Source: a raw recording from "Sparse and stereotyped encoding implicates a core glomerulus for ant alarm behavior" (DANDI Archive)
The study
The authors image odour-evoked calcium signals in the antennal lobe, the brain's first smell centre, of living clonal raider ants (Ooceraea biroi). They ask how alarm pheromones are represented across its glomeruli and how alike this is between individuals. The collection covers several ants given alarm pheromones, general odorants or paraffin oil (negative control).

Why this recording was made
It is one alarm pheromone trial of many, not chosen for what it shows; the same ant has other trials. A worker, 97-104 days into adulthood, receives 3% 4-methyl-3-heptanol from 2.3 to 7.3 s. Olfactory sensory neurons express GCaMP6s (ObirOrco-QF2, 15xQUAS-GCaMP6s), brighter when calcium rises in their axons. Two-photon imaging of the right antennal lobe; up is lateral, right is anterior, though the picture may be rotated or mirrored. Left: fluorescence, dim planes brightened. Right: rise over the first two volumes, black 0% or less to white +150%; falls are not shown, and movement or depth drift can cause speckle, patches or bright edges. Each frame is a maximum projection of 8 of 33 planes (35-140 µm deep), so depth is lost. Sideways shifts were corrected per plane. 40 frames, about 1.2 s apart, 0 to 47.18 s; 0.385 µm per pixel.

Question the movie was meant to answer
Does fluorescence in the antennal lobe change around the odour pulse, and if so where, when and for how long?

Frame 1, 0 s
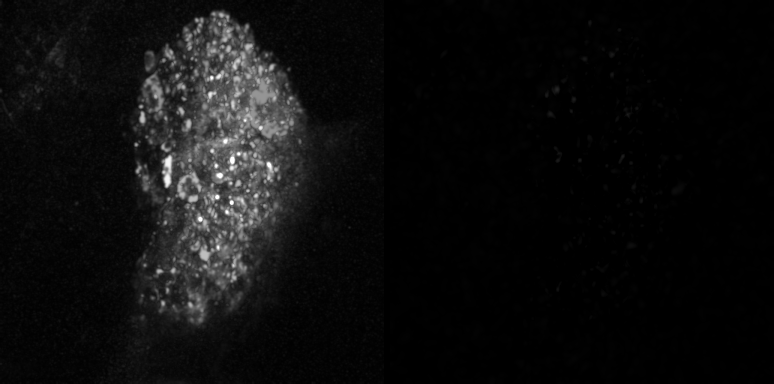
The lobe is at rest: the pheromone has not yet arrived, and the olfactory sensory axons carry only their baseline calcium. These neurons sit in the antenna, where odorant receptors paired with the co-receptor Orco turn odour binding into spikes. In insects generally, axons carrying the same receptor converge on one or a few glomeruli, where they excite projection neurons and local interneurons. Clonal raider ants have roughly 500 glomeruli, reflecting their large receptor family.

Because GCaMP6s is made only in Orco-positive neurons, resting fluorescence fills the elongated lobe and nearly stops at its border, leaving the neighbouring brain dark. The texture is uneven: a few ring-like outlines near one edge are probably terminals crowded at glomerular rims, as in other Hymenoptera, while the many bright specks could be axon varicosities, reporter aggregates or autofluorescent granules. Their brightness alone does not indicate activity.

The change map is almost empty, with faint scattered flecks and no glomerulus-sized patch; that is expected, since this volume helps define the baseline. The experiment asks whether 4-methyl-3-heptanol, an alarm pheromone, recruits a few glomeruli or many. Calcium should rise in terminals whose receptors detect it, and GCaMP6s should report the decline with some lag.

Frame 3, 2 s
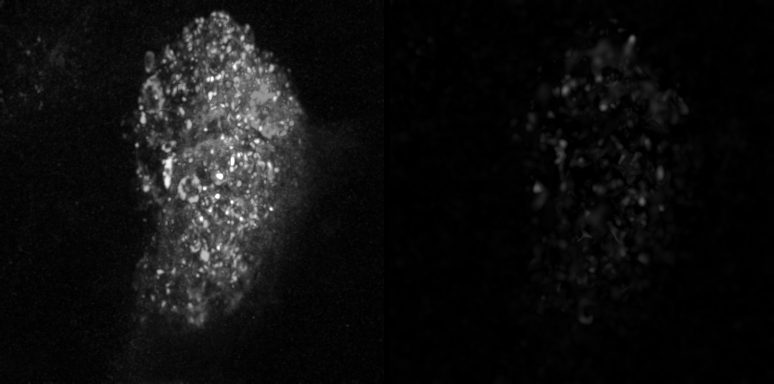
The brain has probably shifted in depth just as the pheromone pulse opens, and no clear odour response can yet be separated from that movement. The change map stayed almost empty through the second volume, then filled in one step with weak specks spread over most of the lobe. The axon terminals in view changed too: some bright varicosity-like points faded, others appeared, and the ring-like outline in the middle of the lobe changed shape. The faint texture outside the lobe also switched from streaks to dots, which calcium in Orco neurons would not explain.

A muscle contraction or haemolymph pressure change could move the brain this way; whether the ant was reacting to the odour or its airflow is unknown. Soft, weak patches at the broad end of the lobe and along its flank could include the first calcium entry into terminals. Only a few glomerulus-sized areas that strengthen and then decline on their own schedule would support that, because a depth shift should change specks and patches across the lobe together.

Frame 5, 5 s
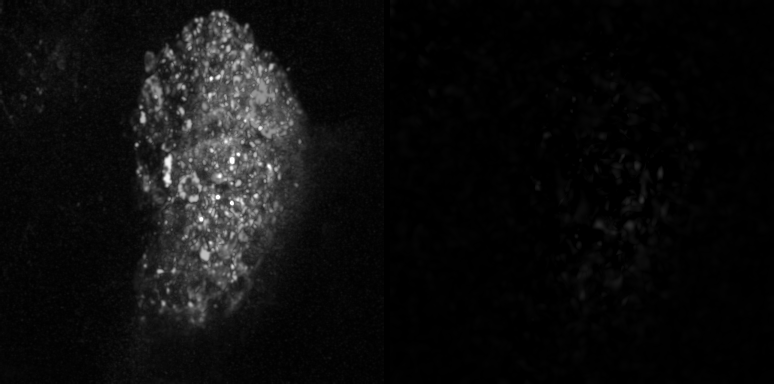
The brain appears to have moved back toward its resting depth, and midway through the pulse the sensory axons show no convincing response to the pheromone. The pattern of weak rises held almost unchanged for a second volume, then nearly vanished in one step. The specks and the softer patches at the broad end and flank disappeared together, while bright terminals and the mid-lobe ring changed appearance again. That joint loss while odour is still flowing fits a reversed shift better than calcium clearance: GCaMP6s usually fades over a second or more, and glomeruli would not be expected to shut off in unison.

The soft patches now look unlikely to be odour responses, though a brief one is not excluded. The few flecks left in the mid and lower lobe are probably residual misalignment. Delayed odour arrival, weak responses or responding glomeruli outside these eight planes could explain the quiet.

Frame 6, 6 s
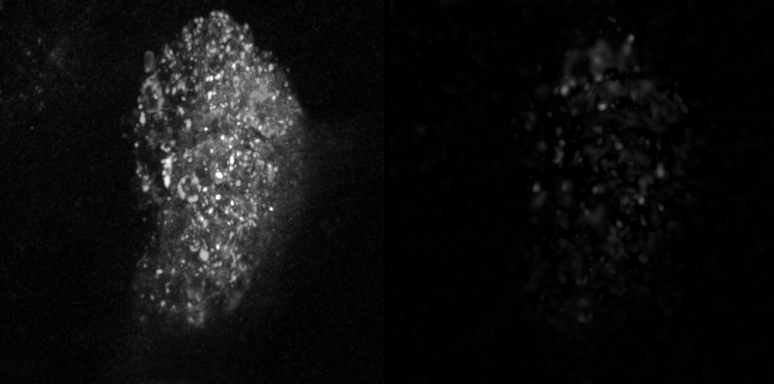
The brain has probably shifted in depth again late in the pulse, so any calcium entry into the sensory axons is still mixed with movement. Within one volume, weak rises returned across most of the lobe as scattered specks. In the same step, bright varicosity-like points changed, the elongated bright body on the flank shrank and the mid-lobe ring changed outline. The faint texture outside the lobe changed too, which calcium in Orco neurons would not explain.

Soft, roughly glomerulus-sized patches are now clearest at the tip of the broad end, with weaker ones just below it. Pheromone-driven calcium in a few groups of terminals could produce them. However, soft patches appeared in this region during the first suspected shift and vanished with the specks, so tissue tilting into view remains at least as likely. Patches that outlast the specks, or strengthen while the terminals look as they did at rest, would favour an odour response.

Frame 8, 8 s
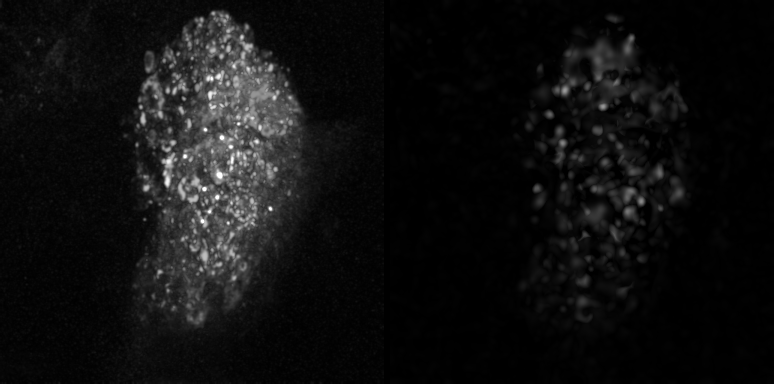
The sensory axons probably begin to respond as the pulse ends, at one compact site that starts to stand apart from the movement. This patch, on the flank opposite the elongated bright body, stayed at baseline through the earlier shifts, even when specks covered most of the lobe. It first brightens at 7 s, about 5 s after the recorded odour onset, and roughly doubles by 8 s. Calcium entering terminals that detect 4-methyl-3-heptanol could do this, with the lag set by odour delivery and the slow reporter.

The brain is probably still drifting in depth as well, so the case is not yet firm. Weak rises strengthen and spread over two volumes, including into the narrow end, while different varicosity-like points come into view and small ring-like outlines become clear in the lower middle of the lobe. Calcium can brighten a terminal, but it should not replace one set of structures with another. The soft patches at the tip of the broad end brighten slightly and others strengthen in mid-lobe; these grow along with the specks, as they did in earlier shifts.

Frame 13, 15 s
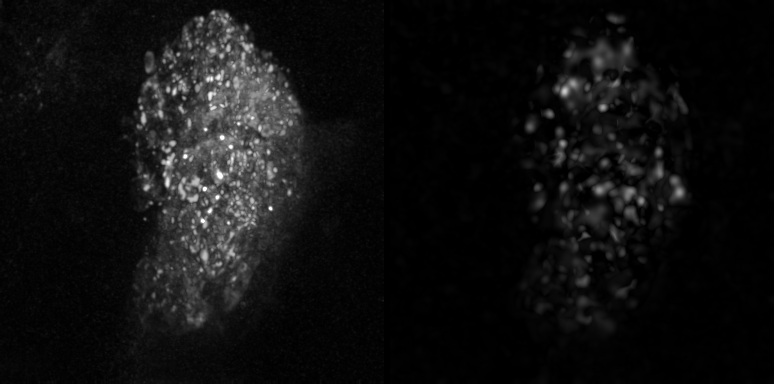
Two sites now behave as expected of terminals responding to the pheromone, each on its own schedule. The compact flank patch keeps brightening at 10 s while the rest of the lobe briefly dims, and strengthens further by 13 s. A soft patch about 7 µm across, roughly glomerulus-sized, appears at the tip of the narrow end by 10 s and reaches its plateau by 12 s. Odour-driven calcium fits both better than movement. In a repeat trial of this ant with the same odour, the same two places rise at about the same times, while neither does with the related pheromone 4-methyl-3-heptanone.

A rise that outlasts a 5 s pulse is not a problem: in that 4-methyl-3-heptanone trial the strongest glomerulus peaks near 13 s and fades over tens of seconds. Lingering odour, prolonged firing or slow calcium clearance could explain this.

Elsewhere the lobe has mostly settled at a new depth, with varicosity-like points and mid-lobe rings keeping their places. A cluster below the broad tip strengthens through 13 s, and a spot on the same flank peaks around 12 s, then weakens. Slow residual drift remains the likelier cause there.

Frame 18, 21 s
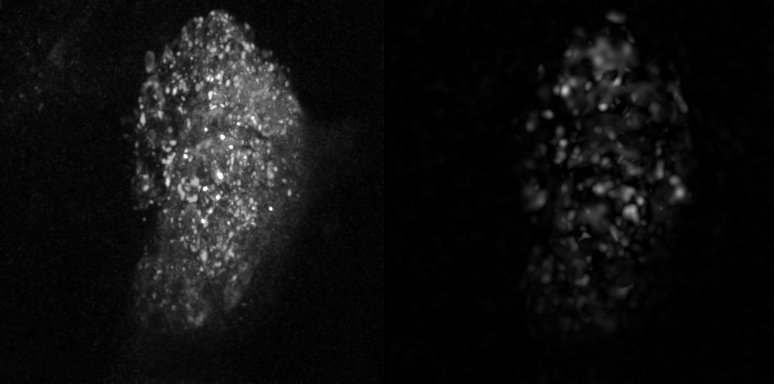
The lobe has settled into a movement plateau, on top of which the two responding sites follow their own course. The soft patch at the narrow end is strongest near 16 s and falls by about a quarter by 21 s, while the average rise over the lobe stays level. The compact flank patch holds high, 8 to 14 s after the odour stopped. Calcium clearing slowly from pheromone-sensitive terminals would give such a fade, and prolonged firing or lingering odour such a plateau.

Most other rises look like tissue held at a displaced depth. Nearly all varicosity-like points keep their places, and the weak rises at the tip of the broad end and in the cluster below it hold almost the same strength.

A compact patch in the lower middle of the lobe strengthens by about 16 s and again at 21 s. It overlaps the glomerulus that responds most to 4-methyl-3-heptanone in this ant, so weak odour-driven calcium is possible, but movement affects this region strongly. A soft patch beside the elongated bright body spreads at 21 s, and the spot on that same flank keeps fading; local tissue creep could explain both.

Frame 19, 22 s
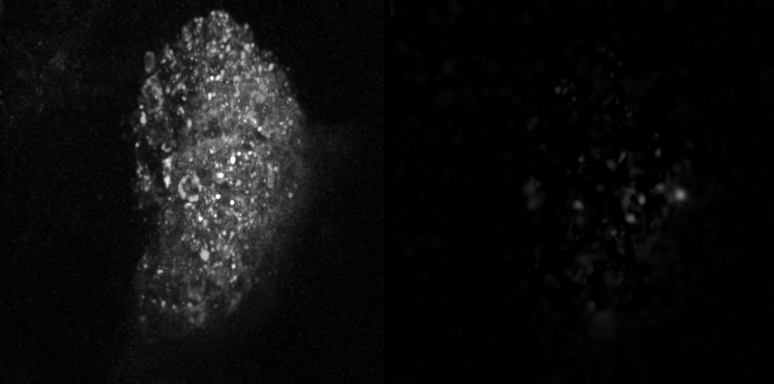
The brain has probably snapped back close to its resting depth, and this strips away the movement rises and leaves the probable odour response exposed. Within one volume the weak rises vanish over nearly the whole lobe, including the tip of the broad end and the cluster below it. Varicosity-like points are exchanged at the same moment and the mid-lobe ring becomes distinct. Calcium in separate receptor types would be unlikely to clear this synchronously.

The compact flank patch stays in place and is now the strongest rise in the lobe, although the same site was at baseline at the similar depth reached at 5 s. The soft patch at the tip of the narrow end also survives, little changed. Both therefore pass the test of outlasting the specks, which makes persistent calcium about 15 s after the pulse the best reading, with residual misalignment a weaker alternative.

The spot that had been fading beside the broad-end cluster is nearly gone, so it was probably movement. A soft patch beside the elongated bright body and small spots in the lower middle also remain; their cause is unclear.

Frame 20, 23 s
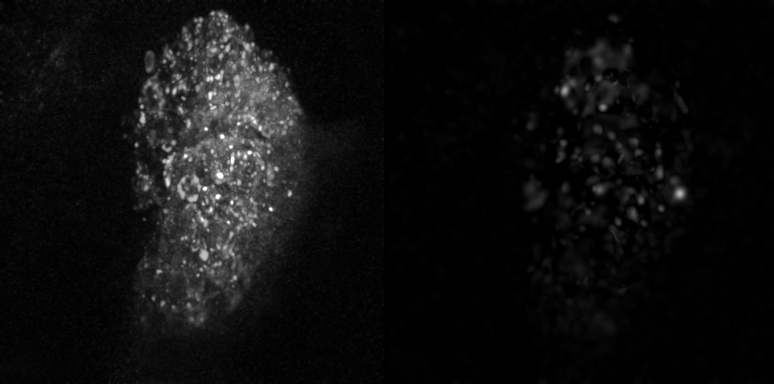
The brain has probably slipped in depth again about 16 s after the pheromone stopped, so most returning rises in the sensory axons are movement. Within one volume, soft weak rises return at the tip of the broad end and the spot cluster below it, with many specks through mid-lobe. The mid-lobe ring loses definition and a different set of varicosity-like points becomes bright. The tip's soft rises have come and gone with the specks on each shift, which argues further against odour-driven calcium there.

The compact flank patch stays in place and brightens slightly across both shifts, and the soft patch at the narrow end also persists, so neither depends simply on these jumps. The flank patch has a bright core only about 4 µm across, centred on one varicosity-like point with a dimmer halo. It may therefore be a cluster of terminals within one glomerulus rather than a whole glomerulus. A granule newly in view could look the same in this trial alone, but would not explain why the site rises again after the same odour in a repeat trial.

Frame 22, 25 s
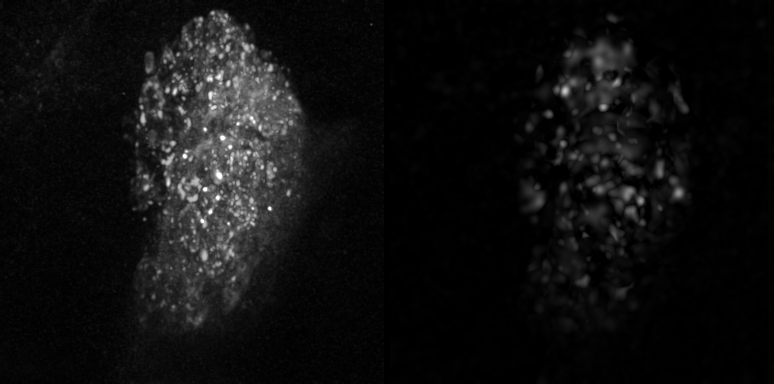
The brain is probably sliding further in depth, about 18 s after the pheromone stopped, while the two odour-related sites decline against the trend. The slide is gentle in the first volume and larger in the second. Weak rises strengthen at the tip of the broad end, in a clump of patches in the lower middle of the lobe, and into the narrow end. Meanwhile a new bright varicosity-like point appears in mid-lobe, others fade, and the elongated body on the flank changes outline, as tissue passing through focus would.

The compact flank patch dims as most of the lobe brightens, and the soft patch at the narrow tip keeps weakening. Calcium clearance can explain the two falling together. The flank's quick drop probably also includes its small bright core leaving best focus, so its exact decay cannot be read here. The lower-middle clump has several adjoining patches and might include local terminal activity, but over these two volumes it grows with the specks.

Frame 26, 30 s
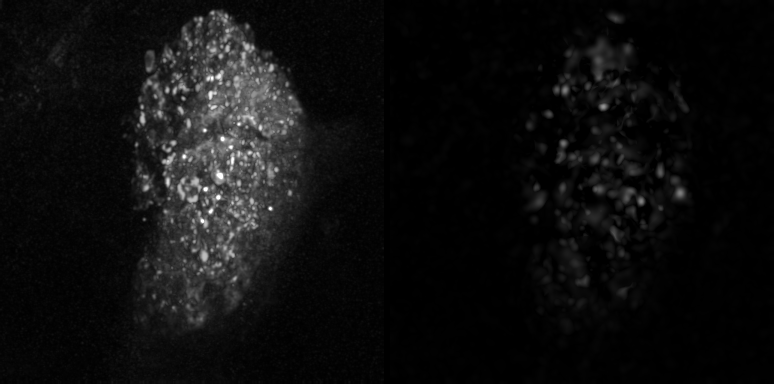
The response at the narrow end has almost run its course, while the compact flank patch is still raised about 23 s after the pheromone stopped. The soft narrow-end patch has fallen to about a quarter of its 16 s peak. The flank patch barely changes from 25 to 30 s, even as its surroundings dim. Different odour affinity, firing duration or calcium clearance in two receptor types could explain the different persistence.

The brain probably held one depth for about 4 s and then slipped partway back toward rest. From 25 to 29 s the varicosity-like points keep their places and most weak rises barely change. Then, within one volume, rises dim together at the tip of the broad end and in the cluster below it, while the mid-lobe ring sharpens and streaks reappear outside the lobe. The reversal looks incomplete: unlike at 22 s, many sites keep a fainter rise.

The lower-middle clump had already begun to fade by 29 s, before that step. A weak response declining there is possible, but it then falls with everything else, so movement cannot be separated from it.

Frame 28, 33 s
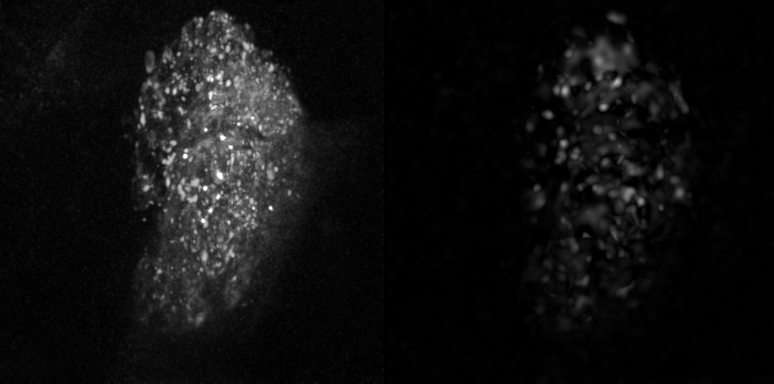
The brain is probably sliding away from its resting depth again, about 25 s after the pheromone stopped, which would make the sensory axons look brighter without any new calcium. The slide is gradual: a slight strengthening by 31 s, then a larger step by 33 s. Weak rises grow together in the soft area at the tip of the broad end, in the lower-middle clump and into the narrow end. These regions should be served by different receptor types, so joint odour activation this late is unlikely. The mid-lobe ring also loses definition and the texture outside the lobe fades.

The compact flank patch dims slightly as its surroundings brighten, continuing a slow decline since 23 s. Fading calcium explains that trend, while a small core moving out of best focus probably adds to it. The soft patch at the narrow tip stays near baseline despite the slide, as expected if its earlier brightness was a response that has ended.

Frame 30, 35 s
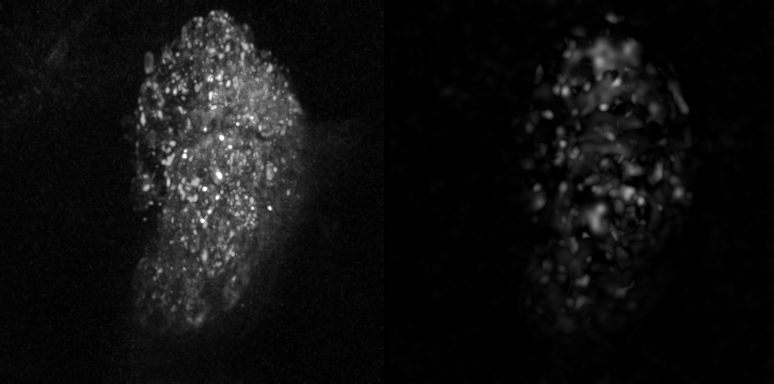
A soft patch of axon terminals in the lower middle of the lobe brightens on its own, the most localized change for some time, though about 28 s after the pheromone stopped. It is diffuse at 33 s, slightly stronger at 34 s and clearly brighter at 35 s, while the compact spots beside it and most other weak rises barely change. At roughly 10 to 14 µm across, it could be one or two glomeruli, so calcium entering terminals of a single receptor type is possible, from spontaneous firing or lingering odour.

Movement still competes with that reading. As the patch brightens, streaks sharpen outside the lobe, the narrow end shows clearer outlines with slightly weaker rises, and the soft area at the broad tip strengthens a little. The brain has therefore probably tilted or shifted slightly, which could bring a brighter glomerulus into view. A fade while its neighbours hold steady would favour calcium; nothing here resembles a response locked to the pulse.

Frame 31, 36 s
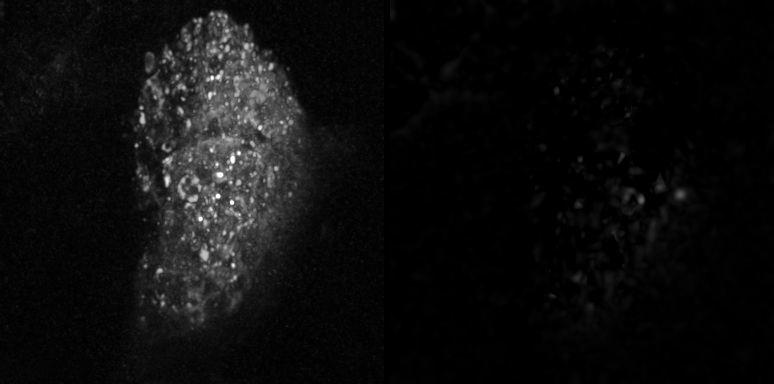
The brain has probably snapped back close to its resting depth about 29 s after the pheromone stopped, taking nearly all the apparent rises in the sensory axons with it. Within one volume, weak rises collapse across the broad tip, the mid-lobe and the soft lower-middle patch. The mid-lobe ring becomes crisp and many varicosity-like points are exchanged, which calcium clearance would not produce.

The lower-middle patch fails the test I set at 35 s: it disappears with its neighbours instead of fading alone, so a glomerulus tilted into view now explains it better than terminal firing.

The compact flank patch is again the strongest rise left, at about two thirds of its strength on the return at 22 s, and the soft patch at the narrow tip, present then, is nearly gone. Comparing the two returns largely removes the movement, so this looks like a slow decline of odour-evoked calcium at both sites. The match in depth is imperfect, because a faint ring of rise persists nearby and a weak branching rise appears outside the lobe, where Orco axons are not expected.

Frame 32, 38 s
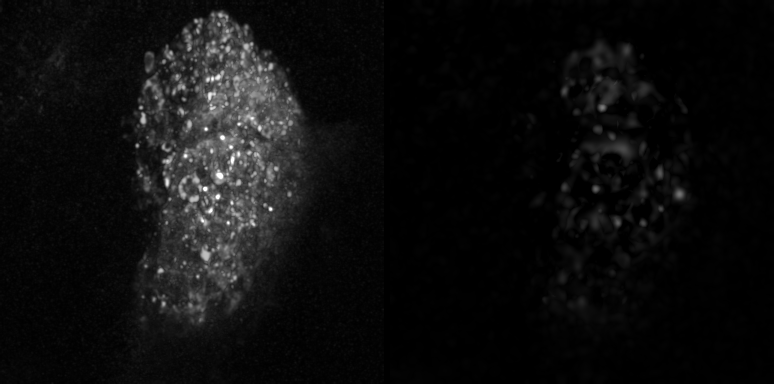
The brain has probably slipped away from its resting depth again, about 30 s after the pheromone stopped, so the new rises in the sensory axons are again best read as movement. Within one volume, soft rises return together at the tip of the broad end and in mid-lobe, with compact spots scattered between them. Different varicosity-like points become bright as others fade, and the curved boundary across mid-lobe loses its crisp outline.

The most distinctive rise is a diffuse crescent lying along that boundary. Calcium in a group of terminals could produce it, but tissue at a curved border moving into view explains both the shape and the blurring.

The faint ring and the branching rise outside the lobe, both present at 36 s, vanish in the same step, supporting my reading of them as misalignment. The compact flank patch persists almost unchanged, so this shift does not test whether it holds calcium.

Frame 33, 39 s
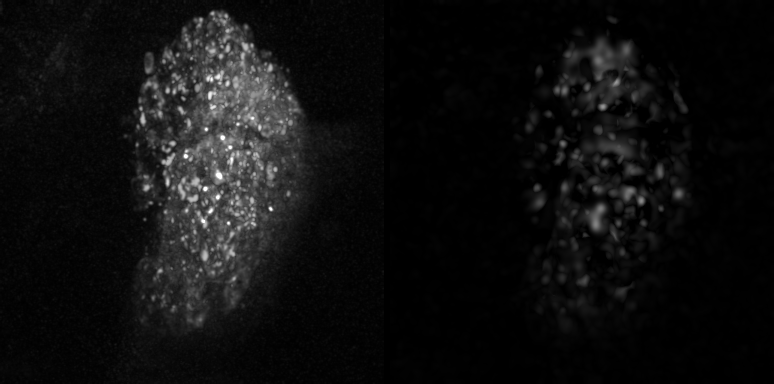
The brain is probably sliding further from its resting depth, about 32 s after the pheromone stopped, and the sensory axons again seem to brighten mainly because different terminals come into view. Within one volume, rises strengthen at the tip of the broad end, multiply as compact spots along the flank and through mid-lobe, and reach further into the narrow end. The mid-lobe ring breaks up into separate bright points, a change of structure that calcium entry would not produce.

The soft lower-middle patch returns, now elongated and among the strongest rises, in about the same place as at 35 s. Spontaneous firing in one or two glomeruli could brighten it, but its loss on the return at 36 s and reappearance with this slide fit a glomerulus moving in and out of view. The crescent along the mid-lobe boundary becomes less conspicuous as its surroundings brighten. The compact flank patch dims slightly, which fits continued calcium clearance as well as a small core leaving best focus.

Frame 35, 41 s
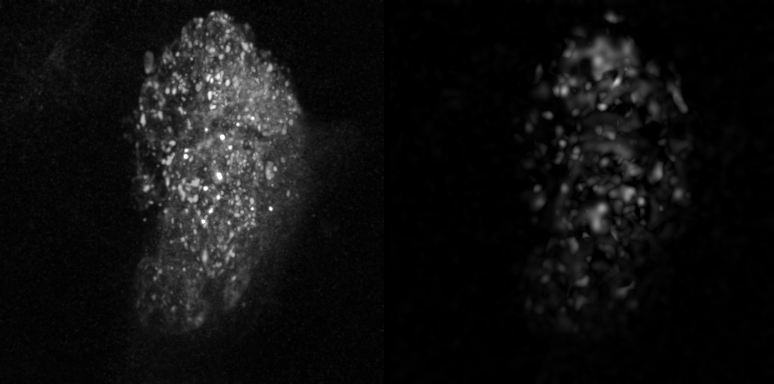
The brain is probably still sliding or tilting gently in depth, about 34 s after the pheromone stopped, and the sensory axons show no separate calcium event. The lobe barely changes in the first volume; in the second, weak rises broaden at the tip of the broad end, while the diffuse crescent along the mid-lobe boundary resolves into thinner, curved bands. Most varicosity-like points keep their places, but the narrow end shows clearer outlines and a darker gap between its parts, a structural change that calcium would not produce.

Rises also strengthen as a thin strip along the upper flank and a small spot at the very edge of the tip. These follow the lobe's border, as expected when tissue moves or deforms there. The lower-middle patch stays strong but becomes slightly more diffuse. Prolonged firing in one or two glomeruli could sustain it, but a glomerulus held in view remains likelier, given its earlier disappearance and return with movement.

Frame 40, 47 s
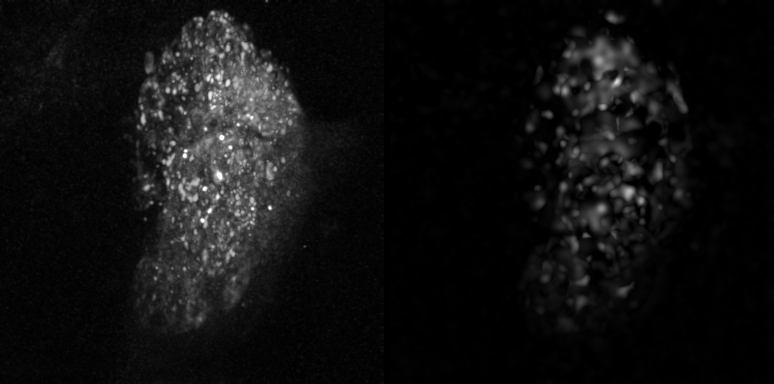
The lobe holds almost still for the last 6 s, ending about 40 s after the pheromone stopped, and the sensory axons show no new response. Nearly all varicosity-like points keep their places, and the weak rises at the tip of the broad end and along the upper flank stay nearly constant, as expected of tissue resting at a displaced depth.

The soft lower-middle patch dims gradually from about 44 s while the compact patch beside it holds. That partly meets the test I set at 35 s, so declining calcium in one or two glomeruli is possible. However, faint rises spread along the flank and the narrow end's border over the same seconds, so a slow tilt carrying the patch out of focus remains likelier.

The compact flank patch ends at less than half its peak, and the narrow-end patch is close to baseline. Across the recording, these two sites best fit a pheromone response: both rise around the end of the pulse, survive the return toward rest at 22 s and then fade. The same two sites rise and fade in a repeat trial of this ant. Other weak responses hidden by movement, or outside these planes, cannot be excluded.

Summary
Olfactory sensory neurons in the antenna send axons into the antennal lobe, where in insects generally those sharing a receptor converge on one or a few glomeruli. An odorant that activates the receptor should raise calcium in those terminals and brighten GCaMP6s there. Most of what changes in this movie is probably movement. Weak rises spread across the lobe near pulse onset (2 s), nearly vanished (5 s), returned (6 s) and held as a plateau from about 15 to 21 s, then collapsed at 22 s and 36 s and returned each time. Bright varicosity-like points and the mid-lobe ring changed with most of these steps, which calcium would not cause. Beneath this, two sites kept their own time course. A compact patch on the flank opposite the elongated bright body rose from 7 s, reached its highest values between about 16 and 23 s and declined slowly. A soft patch at the tip of the narrow end rose from about 8 s, was strongest near 16 s and was almost back to baseline by 30 s.

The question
Yes, probably: fluorescence rises at two small sites around the end of the pulse, about 5 s after its recorded onset, for roughly 20 s at the narrow end and 40 s or more at the flank. The delay may include odour travel, since this ant's response to 4-methyl-3-heptanone becomes clear only near 6 s. Both sites remain when the lobe returns close to its resting depth at 22 s, though neither was raised at 5 s. In a repeat trial of this ant with the same odour, both sites rise and fade similarly, and neither does with 4-methyl-3-heptanone. Sparse activation fits other work, in which only a small fraction of about 500 glomeruli respond to alarm pheromones and one responds to 4-methyl-3-heptanol but not to the ketone [PMC11265976]. Whether either site is that glomerulus is unknown. No paraffin oil trial was compared, and further responses could be hidden by movement or lie outside these planes.

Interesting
1. The two sites differ in persistence: the narrow-end patch halves within about 10 s of its peak, while the flank patch is still raised 40 s after the odour. The receptors may differ in affinity or adaptation, or the flank terminals may clear calcium slowly. Confidence in a response is fairly high; the mechanism is a guess. Varying dose and pulse length would test it.

2. A compact patch in the lower middle of the lobe grows from 8 to 21 s, then weakens, and overlaps the glomerulus that responds most to 4-methyl-3-heptanone in this ant. It could be a weak shared alarm response, but it largely collapses with each movement and is not clear in the repeat trial. Confidence is low. Depth-registered volumes would settle it.

3. The brain's apparent displacement begins near pulse onset, but it also recurs without further odour, with brief returns at 5, 22 and 36 s. Muscle contraction or haemolymph pumping could drive it, perhaps as part of alarm arousal; the link to the pheromone is a guess. Paraffin oil trials with simultaneous filming of the body would test it.

4. A smooth patch of terminals on the broad end's flank is about a fifth dimmer at 36 s than at 0 s, roughly twice the loss of the lobe as a whole, and it also fades in this ant's repeat and 4-methyl-3-heptanone trials. Inhibition specific to this odour is therefore unlikely; bleaching, adaptation or depth change are possible. A second, calcium-insensitive label would separate them.

